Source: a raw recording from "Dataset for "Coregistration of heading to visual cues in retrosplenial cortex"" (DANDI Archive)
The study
The authors ask how mouse retrosplenial cortex aligns the sense of heading with visual landmarks. Awake mice are head-fixed under a two-photon microscope inside a round, air-floated chamber with visual cues on its wall. Across the collection, heading relative to the wall changes by motor, by the mouse's paws or by turning the mouse, and local neurons or incoming axons are imaged.

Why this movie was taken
It is one of many recordings, not chosen for what it shows. A motor turns the chamber (wall and floor) around female mouse SKKS091 (TITL-GCaMP6s, Slc17a7-Cre). Excitatory neurons express GCaMP6s; brightening reports calcium rises from firing. One grayscale panel, 1.63 µm per pixel, about 780 µm across. Heading starts at 168° and advances about 30° every 1.5 s; full turns end at 18.0, 35.8 and 53.8 s. This is the first rotation block, lit according to the protocol; cue positions were not recorded. The clip covers 0 to 59.6 s in 150 frames, each averaging 4 raw frames (0.4 s apart, assuming 10 raw frames/s; the file states about 20), so fast changes are blurred. It is a central crop of an excerpt, lightly smoothed, with fixed contrast. Sideways motion was corrected, but focus shifts remain; the picture may be rotated or mirrored.

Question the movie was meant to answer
Does the activity of individual retrosplenial neurons vary with heading relative to the chamber, and if so, how consistently from turn to turn?

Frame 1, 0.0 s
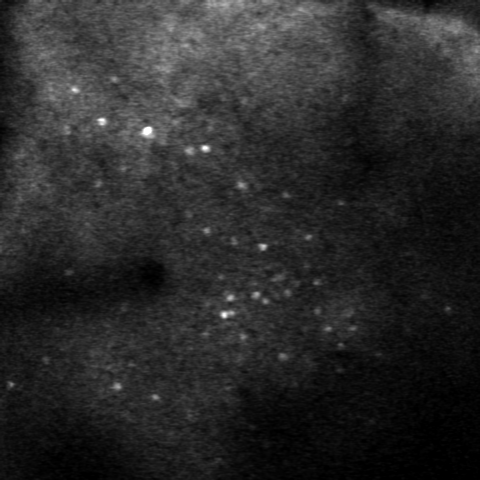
Retrosplenial cortex links where an animal is heading to what it sees, and its excitatory neurons are the cells reporting here. In other work, this area receives visual cortical input along with head-direction signals from the anterior thalamus and spatial signals from the hippocampal formation. When a neuron fires, calcium enters through voltage-gated channels and binds GCaMP6s, which brightens within tenths of a second and then fades, by half in about 0.4 to 0.65 s in other GCaMP6s transgenic mice [PMC4177405]. Repeated spikes therefore leave a glow that can outlast the 1.5 s in which the chamber turns about 30°.

The motor will turn wall and floor around a head that stays still. The vestibular system should therefore sense no head rotation, leaving visual cues, and perhaps the floor moving under the paws, to drive any change. A heading-tuned neuron should brighten at similar headings on every turn.

At the 168° start, a small minority of neurons stand out: a few very bright somata in one part of the field and a looser cluster of mostly dimmer ones near its centre. The hazy glow between them is probably neuropil, the mixed signal of dendrites and axons, and the dark bands are probably blood vessels blocking light. Sparse activity fits this cortex, but one frame cannot separate recent firing from high resting fluorescence or strong indicator expression.

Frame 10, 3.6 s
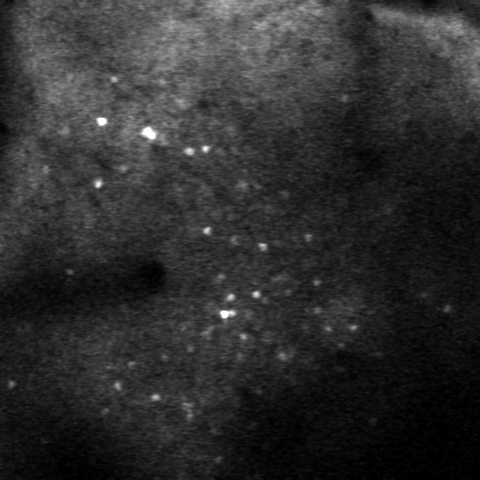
Different neurons are becoming active as heading moves from 168° to about 228°, while others fall quiet. In the group of brightest cells, the outermost soma fades gradually and is nearly lost by about 2.8 s, so its initial glow was probably left over from firing before the clip, as firing tailed off, pumps cleared its calcium and GCaMP6s released it. A cell touching the brightest soma, about 10 µm away, emerges at 1.6 s and keeps brightening, and a soma that began dim is clearly bright by 3.2 s.

In one adjacent pair, one cell dims while its partner slightly brightens. Such opposite changes between neighbours argue against a shared cause such as arousal or uniform dimming, though a small focus shift could contribute. Several central cells stay lit, which could mean sustained firing or high baseline fluorescence. Heading may be driving this turnover, but so could spontaneous activity or movement; only repeats at the same headings can tell.

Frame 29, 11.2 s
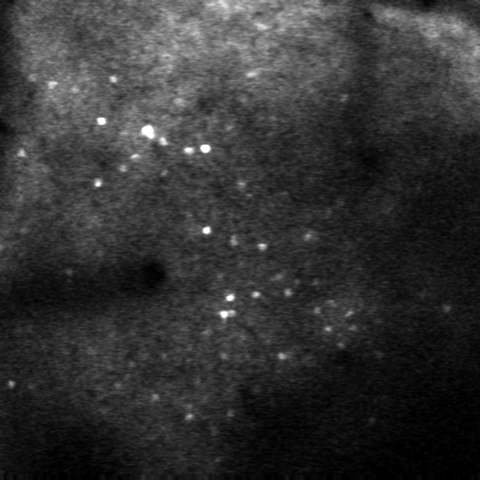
Activity keeps passing between neurons as heading moves from 228° to about 18°, just over half of the first turn. In the group of brightest cells, one soma at the outer edge lights up by 4.8 s (258°), stays bright through 288° and fades by 8.8 s, while a neighbour roughly 40 µm away becomes clear by 10.0 s (348°). In a nearby pair, one cell is the brighter at 4.8 s; its partner climbs between 8.0 and 9.6 s to near the brightest level and holds there through 11.2 s. A climb over several samples, then a plateau, suggests repeated spikes adding calcium faster than it is cleared.

These rises at different headings are what tuned cells would produce, but one pass cannot exclude chance or movement. At 6.0 s several steady cells dim together, others appear, and most reverse by 7.2 s, so a brief focus shift is likelier than firing there. Several somata stay bright across these headings, suggesting weak tuning or high baseline fluorescence.

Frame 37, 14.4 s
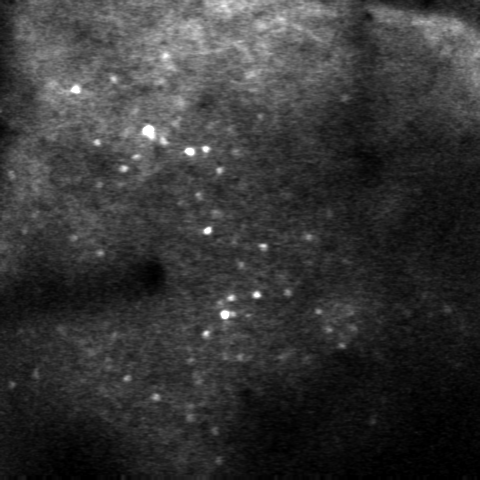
Activity continues to change hands as heading moves from 18° through 48° to 78°. A soma at the edge of the brightest group, brilliant at 11.2 s, falls to about half by 13.2 s and is nearly gone by 14.4 s, slower than clearance after one burst, so its firing probably tails off. About 65 µm away, the outer-edge soma that was bright at 258° to 288° rises again: it becomes distinct by 13.2 s (48°), is very bright by 14.0 s and remains so at 14.4 s (78°). A small central cell also emerges by 13.2 s and brightens. The first rise outlasts one sample, so firing is likelier than a focus flicker, but rises at such different headings within one turn do not suggest a single preferred direction.

The neighbouring pair needs more caution. The partner that led at 11.2 s is overtaken by 12.4 s, leads again at 14.0 s, then drops back at 14.4 s. Several other cells seen at 11.2 s also return briefly at 14.0 s, suggesting a shared shift in depth at that moment. The partner's earlier climb and plateau lasted several seconds, so repeated spikes still explain that better.

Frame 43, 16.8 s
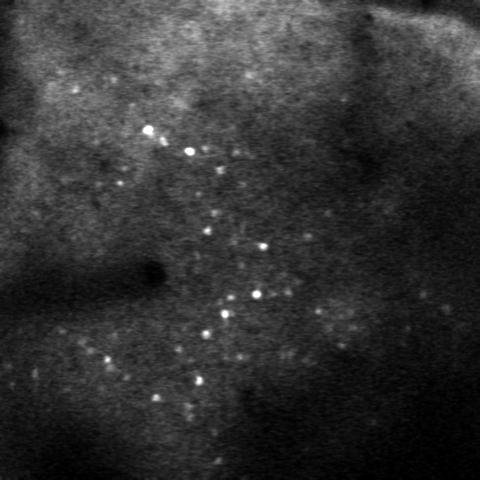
As heading moves from 78° through 108° to 138°, near the end of the first turn, a different set of neurons becomes active. The soma at the outer edge of the bright group, very bright at 14.4 s, holds that level to about 16.0 s and then loses roughly 40% of its signal by 16.8 s. That pace fits firing that has slowed while calcium is cleared and GCaMP6s releases it. Beyond the central cluster, another soma climbs over about 1 s from barely visible to bright by 15.6 s (108°) and stays bright at 138°, so sustained firing is likelier than a flicker. A smaller soma emerges at 15.6 s as a neighbour about 25 µm away fades, then peaks near 16.4 s.

Several dim cells near the bright group also fade together between about 15.2 and 16.0 s, including one of an adjacent pair, so a slow depth shift may contribute. The two brightest somata stay lit, but they are too bright to reveal modest changes. The second turn will test whether these cells return near the same headings.

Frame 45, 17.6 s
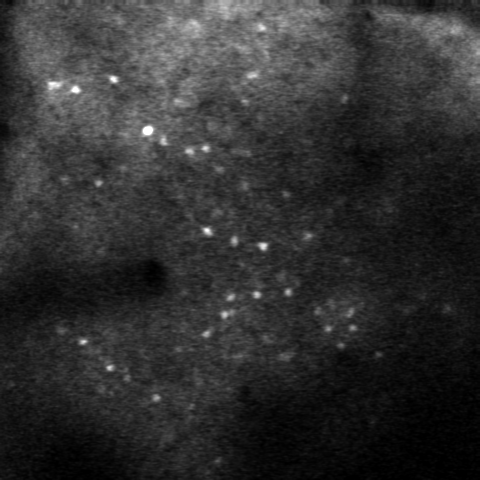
The brain has probably moved under the microscope, because neurons across the whole field appear and disappear together within 0.8 s, and the field also slips sideways at 17.6 s. This is likelier than a new firing pattern as heading nears the end of the first turn; the mouse's own movement may be the cause. A bright soma beyond the central cluster loses most of its signal between 17.2 and 17.6 s, faster than GCaMP6s normally loses calcium. One of the two brightest somata, still brilliant at 17.2 s, is only moderate by 17.6 s, while a soma about 25 µm away brightens. Several central cells fade, and cells at the outer edge of the bright group emerge along with a separate small cluster.

Cells at different depths can trade places as the optical plane shifts, so the opposite changes in neighbours that I took at 3.6 s as evidence against a shared cause are weaker than I claimed. Some newly bright cells may also be firing, since faint rises had begun by 17.2 s, but they need to persist once focus recovers. The brightest soma's saturated signal could hide a change.

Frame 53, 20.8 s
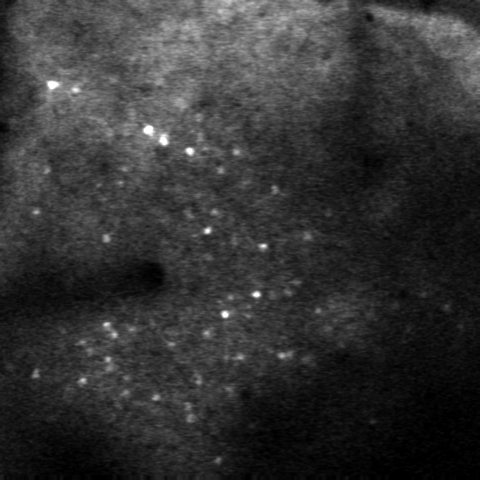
The brain settles back and the second turn begins, passing through 168° to 198°. The shift seen at 17.6 s deepens to 18.4 s, when even the brightest soma drops by about a third and the field is displaced furthest sideways, and mostly reverses by 19.2 s: the soma that had dropped is brilliant again, its partner 26 µm away dims, and the separate small cluster fades. One soma at the far edge of the field is lit only during this shift, a mark of the displaced plane.

With focus recovered, one neuron gives a plausible calcium rise. The soma about 30 µm from the brightest cell is moderate at 19.6 s and brilliant from 20.4 to 20.8 s. Its immediate neighbours stay nearly steady to 20.4 s, so a burst of spikes is likelier than a depth shift. It is not the cell that touched the brightest soma at 1.6 s, and it was dim near 198° on turn one, becoming active only from about 258°, so this rise is not a repeat at the same heading.

Many dim somata below the dark vessel-like band build from about 19.2 s and stand out by 20.8 s. Firing may contribute, but changes elsewhere in the last 0.4 s suggest another small depth shift.

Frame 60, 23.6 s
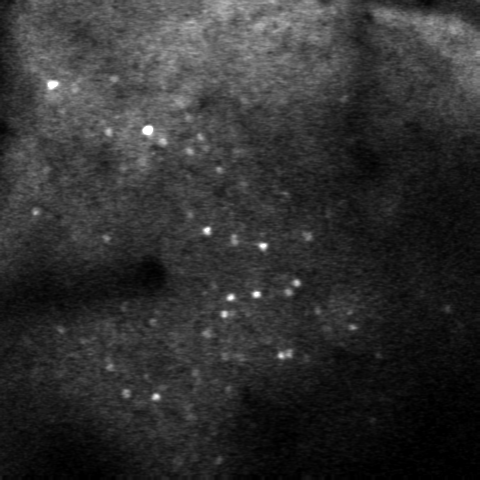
As heading moves from 198° through 228° to 258° on the second turn, two neurons near the brightest cell end a bout of calcium. The soma about 30 µm from the brightest cell, whose burst began as heading passed 198°, is still bright at 22.8 s apart from a dip at 21.6 s, then falls by more than a third by 23.2 to 23.6 s. A soma about 45 µm beyond it fades gradually over roughly 2 s. Both probably fire less while pumps clear calcium and GCaMP6s releases it. The first does not look tuned: on turn one it was dim near 198° to 228° and active from 258° almost to the end of the turn.

In the central cluster, two cells brighten unevenly from 22.4 s and are bright at 23.6 s; firing is possible but needs to persist. The dim somata below the vessel-like band, visible until 23.2 s, mostly vanish by 23.6 s, too quickly and jointly for calcium decay, so their build-up noted at 20.8 s was probably largely depth change.

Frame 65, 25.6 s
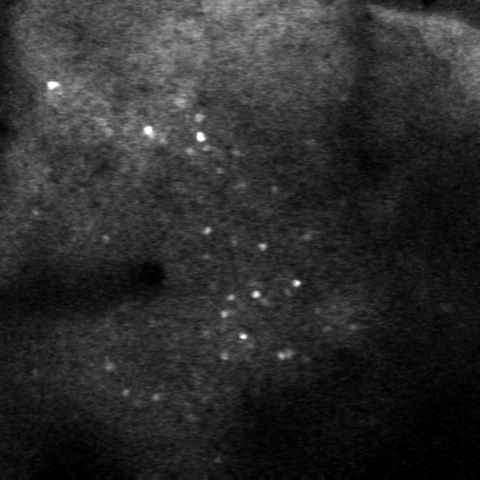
As heading moves from 258° through 288° to 318°, a neuron in the brightest group, about 85 µm from the brightest soma, switches from dim to brilliant. It brightens slightly by 24.4 s, jumps by 24.8 s and holds to 25.6 s, as expected if a burst of spikes loads it with calcium. A central soma, barely detectable at 24.4 s, also becomes bright at 24.8 s and persists.

Depth remains a rival explanation. At 24.8 s the brightest soma changes outline, a cell about 30 µm from the newly brilliant one appears, and two somata below the vessel-like band dim. The early rise favours firing in the first neuron; the central one is less certain. Neither looks tuned so far: the soma that was bright at 258° to 288° on turn one was a different cell, and this one was then undetectable at these headings.

Two bright cells at the upper edge of the central cluster decline over about a second, compatible with calcium clearance or defocus.

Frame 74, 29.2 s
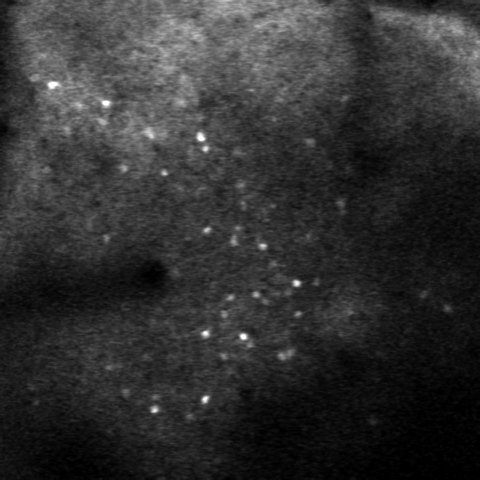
The neuron that has been the brightest soma in its group loses much of its signal as heading moves from 318° through 348° to 18°. It begins to weaken by 26.8 s, a touching cell shows beside it at 27.2 s, and both then fade in parallel and are dim by 28.8 s, while two other brilliant somata stay lit. The fade over about 2 s fits reduced firing and calcium clearance, but two touching cells falling by the same amount also fits both leaving focus, so this is weak evidence of firing. The brightest soma showed no loss at these headings on turn one, which argues against strict tuning.

Beyond the vessel-like band, two outlying somata become bright by 28.0 s (348°) and persist to 18°, so firing is plausible. A third brightens by 27.2 s and also stays lit.

The neuron credited with a burst at 24.8 s dips at 26.0 to 26.4 s and recovers together with a neighbour about 30 µm away, while the field slips sideways. That dip was mostly motion; the neuron's return to full brightness makes sustained activity since 24.8 s more plausible. Small cells emerging across the field by 29.2 s suggest another depth shift.

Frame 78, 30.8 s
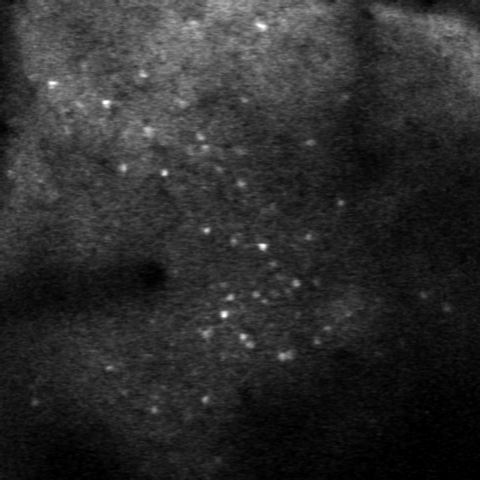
The brain moves as heading goes from about 40° to 65°, swapping many of the neurons in view. At 29.6 s the brilliant soma beside the central part of the bright group and several bright cells below the vessel-like band dim together, other somata appear, and the field slips sideways. One newcomer, about 45 µm from a steadily bright neighbour, is brilliant for two samples, then fades by 30.8 s, so its brightening was probably mostly focus. This confirms the depth shift suspected at 29.2 s.

The soma at the far edge of the field, bright by 30.0 s with a thin process that is probably a dendrite, is the same one that lit during the shift at 18.0 to 18.8 s. It therefore marks the displaced plane better than it reports a burst. Some central cells partly return by 30.8 s, but the brilliant soma near the bright group and the outlying cells below the band do not, so the plane has not gone back to its earlier depth.

A lower central soma brightens from 30.4 s and by 30.8 s exceeds its level before the shift, as a burst loading calcium would produce, though incomplete refocusing could also do this.

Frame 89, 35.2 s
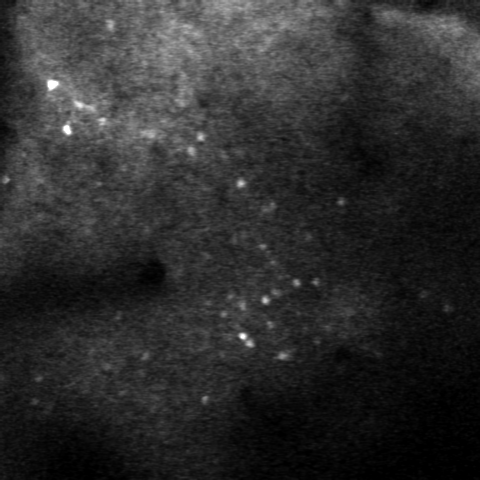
Two neurons about 75 µm apart in the brightest group build up calcium as heading moves from 48° through 78° and 108° to 138°. The inner soma, barely visible at 30.8 s, is bright by 32.4 s (78°), dips briefly and is brilliant by 34.0 to 35.2 s. Its outer neighbour, already bright, grows more intense over several seconds. Repeated spikes outpacing calcium clearance would explain this, though slow focus drift could contribute. The soma in this group that rose near 48° to 78° on turn one was a different cell, about 65 µm away; the inner soma was undetectable at those headings then, so its rise is not a repeat. The displaced plane makes that comparison uncertain.

Many somata bright on turn one and early in turn two stay dim throughout this interval, so the depth change at 29.6 s has lasted. Several central somata drop together by 31.6 s, including the lower one I credited with a burst, so that rise may have been mostly focus. Two somata about 145 µm apart then dim together by 32.4 s, again suggesting a depth shift. By contrast, the far-edge soma fades over about 2 s, fitting recovery from the shift or slowed firing. An elongated profile in the bright group, perhaps a dendrite, brightens late.

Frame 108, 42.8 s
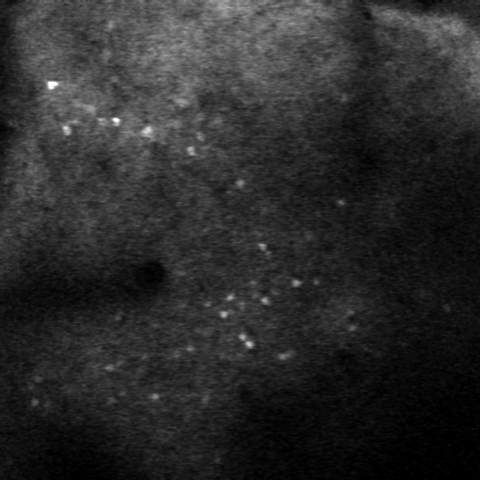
A neuron in the brightest group gives the clearest new response as the third turn takes heading from 168° to 288°. About 80 µm from the inner soma discussed at 35.2 s, it is barely detectable through most of 228°, brilliant by 40.0 s (close to 258°) and still bright at 42.8 s (288°), as a burst loading calcium would produce. It is not one of the somata that brightened near these headings on turns one and two: its place was dark both times. The field slips sideways at the moment it appears, so depth may contribute to the onset, but the signal outlasts that slip by more than two seconds.

A central soma rises, with brief dips, to a peak across roughly 228° to 258° and has weakened by 288°, fitting firing that builds, then slows. In a touching pair, one cell declines over several seconds while its partner becomes the brighter.

The inner soma stays brilliant to about 40 s and then weakens over the next 3 s; waning firing or focus drift could explain it. Its outer neighbour stays brilliant at every heading, so its saturated signal gives no evidence of tuning.

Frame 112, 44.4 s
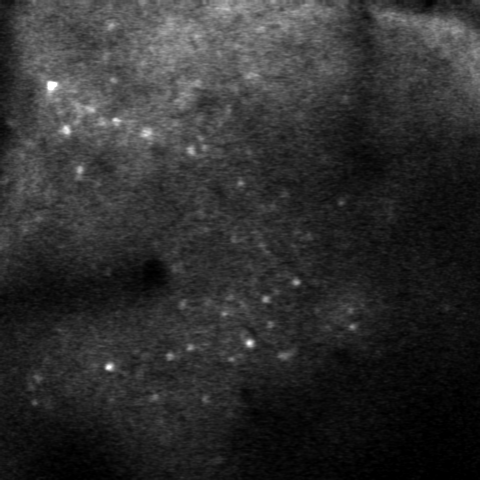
A neuron below the dark vessel-like band shows a convincing calcium build-up as heading moves from 288° to 318° on the third turn. It brightens from 43.2 s, keeps climbing through 43.6 s and remains intense to 44.4 s, as expected if spikes add calcium faster than it is cleared. On turn two the same place was only modestly brighter near these headings, and on turn one it was faint. A second soma, about 70 µm from the inner soma of the bright group, emerges faintly at 43.2 s and is clear by 44.0 s; it was undetectable here on both earlier turns.

The candidate neuron that appeared near 258° stays bright into 318° and weakens only by 44.4 s. That fits a response ending after its favoured headings, but nearby somata also dim slightly then.

Two central cells drop between 43.2 and 43.6 s while others brighten, so depth probably shifted again. In the touching pair, one member nearly disappears and its partner intensifies; firing and a tilt in focus remain hard to separate there.

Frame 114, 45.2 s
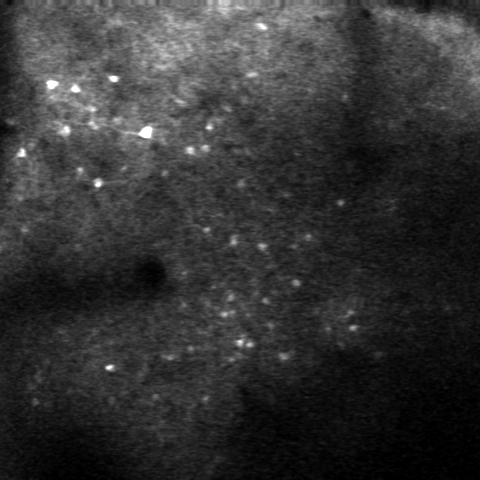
The brain has moved again as heading goes from 318° to 348°, bringing a partly different set of neurons into the imaging plane. Within 0.8 s, somata appear in the bright group, near the field's far edge and in the centre, several cells below the dark vessel-like band dim, and the field slips sideways. The far-edge soma is the one that lit during the shifts at 18.4 and 30.0 s. Several other newcomers occupy the places of somata last bright in the first 20 s, so the plane has left the depth it had held since about 29.6 s. In the lower centre, one soma weakens as another emerges about 16 µm away.

Some newly visible cells may also be firing. The soma at the central side of the bright group jumps from moderate to brilliant by 44.8 s and stays so, with a thin process, probably a dendrite, leading back into the group. It lies within about 5 µm of the soma that was brightest until 26 s, so it may be that cell coming back into focus; a burst could contribute. Another, beside the brightest soma at the group's outer edge, climbs over both samples.

The candidate's weakening at 44.4 s came just before this shift, so it is poor evidence that its response ended.

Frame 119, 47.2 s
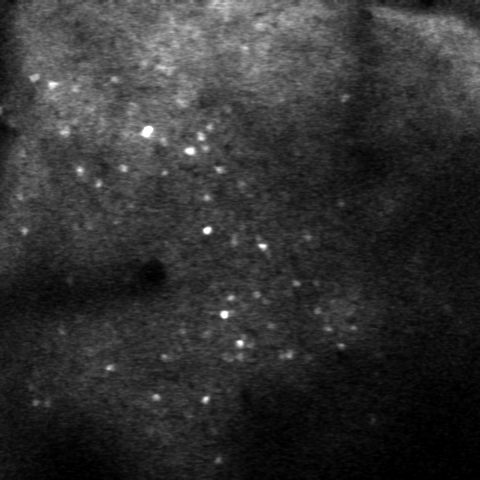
The imaging plane recovers from the movement of 44.8 to 45.2 s and settles, as heading goes from 348° to 18°, nearer to the depth seen early in the movie than to the one held from 29.6 to 44.4 s. The dendrite-like process of the soma at the central side of the bright group is lost by 46.0 s, and several other somata in that group fade. The soma stays brilliant without it, now rounder, much as the brightest soma looked on turns one and two; sustained firing or high baseline fluorescence would both fit, and saturation hides its time course.

The central soma beyond the end of the dark vessel-like band jumps from dim to brilliant at 45.6 s, briefly with a thin process, and holds through 47.2 s. A burst loading calcium fits, but it was also brilliant for much of turns one and two, and two lower central cells brighten over the same samples, so refocusing may be the main cause.

Near the bright group, one of a pair about 25 µm apart becomes brilliant only by 46.8 to 47.2 s while its partner dims; this needs to persist. One outer soma fades over about 1.5 s, compatible with calcium clearance or slow drift. None of these changes yet shows repeatable heading tuning.

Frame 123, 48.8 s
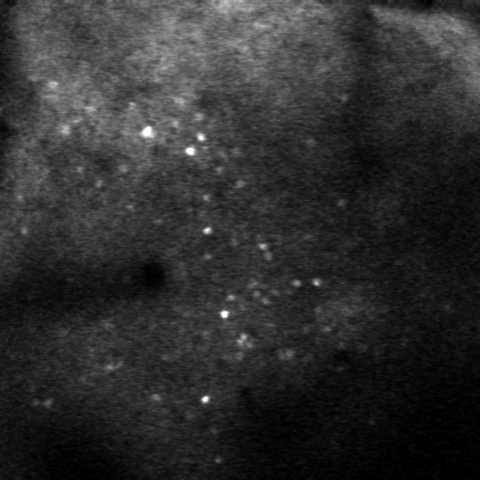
A neuron at the far side of the central cluster gives the best candidate calcium rise as heading moves from 18° to 48°. It is barely visible at 47.2 s, climbs over three samples and is bright by 48.0 to 48.8 s, while a cell about 35 µm away changes less, as repeated spikes outpacing calcium clearance would produce. It does not show a consistent heading response: near 48° it was dark on turn one and only modestly raised on turn two, when the plane was displaced.

Slow depth drift is probably under way too: many scattered somata, including those around the bright group and some beyond the central cluster, fade together over about 1.5 s. A brilliant lower central soma loses brightness over about 0.8 s, which calcium clearance could explain, but its outline shrinks and a neighbour about 10 µm away appears at the same moment, so focus probably contributes.

About 75 µm from the brightest soma, a cell, probably the one that became brilliant at 47.2 s, stays brilliant, making sustained firing more plausible than a brief focus flicker.

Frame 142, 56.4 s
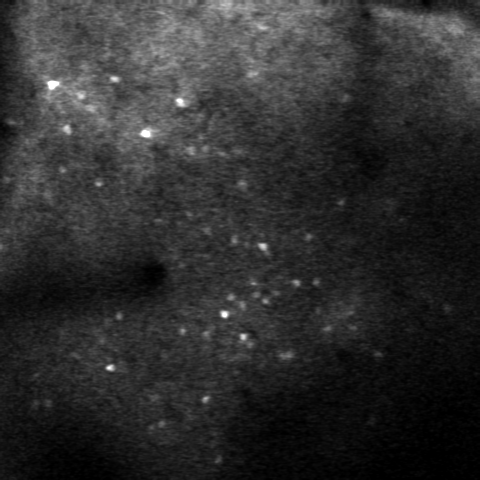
Activity moves to a different set of neurons as the third turn ends and a fourth begins (48° to 198°), interrupted by a strong brain movement. The soma about 75 µm from the steadily brilliant one is still bright at 50.0 s (78°), moderate by 51.2 s and dim by 54.0 s. Slowing spikes and calcium clearance would explain this, but a neighbour about 28 µm away dims too, so slow focus drift may contribute. On turn one this soma was brilliant up to about 138°, where it is now fading, which weakens the case for consistent tuning.

At 53.2 s the field slips sideways, the brightest central soma loses more than half its signal and recovers within 0.4 s, and the far-edge soma that marked the earlier shifts lights again. The cause is motion, not firing.

The candidate at the far side of the central cluster falls by 51.2 s (108°), while its neighbour changes less.

Near 198°, two somata far apart become bright by 56.4 s; the outermost had begun brightening by 55.2 s. Bursts are plausible, but they need to persist. Another, below the vessel-like band, peaks during the 53.2 s movement, drops back and is bright again at 56.4 s, so focus shapes at least part of its course.

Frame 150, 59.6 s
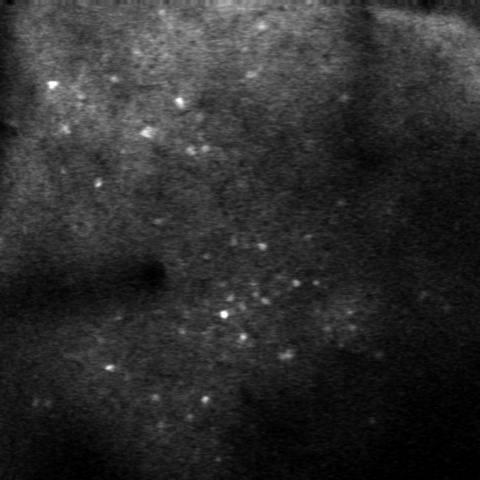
The fourth pass does not reproduce the candidate heading response of 42.8 s. As heading moves from 198° through 228° to 258°, that soma stays undetectable. It either stayed quiet or lies outside the present plane, which has changed since then, so the candidate is not confirmed as tuned.

The brilliant soma at the bright group's outer edge stays bright across all three headings, more like sustained activity or high baseline. About 170 µm away, another falls from brilliant to moderate and blurred by 59.2 s, with a partial rebound at 58.0 to 58.4 s, so depth change probably adds to any slowing of firing.

Depth clearly shifts at 57.6 to 58.0 s: the brightest central soma dims and recovers by 58.4 s, while cells beyond the cluster briefly appear. The second of the two somata that brightened near 198° stays bright to the end, so its rise outlasts this shift and firing is plausible. Two weaker rises also outlast it: one member of a pair about 24 µm apart, and a soma below the vessel-like band.

By eye, these turns show changing activity but establish no reliable heading tuning.

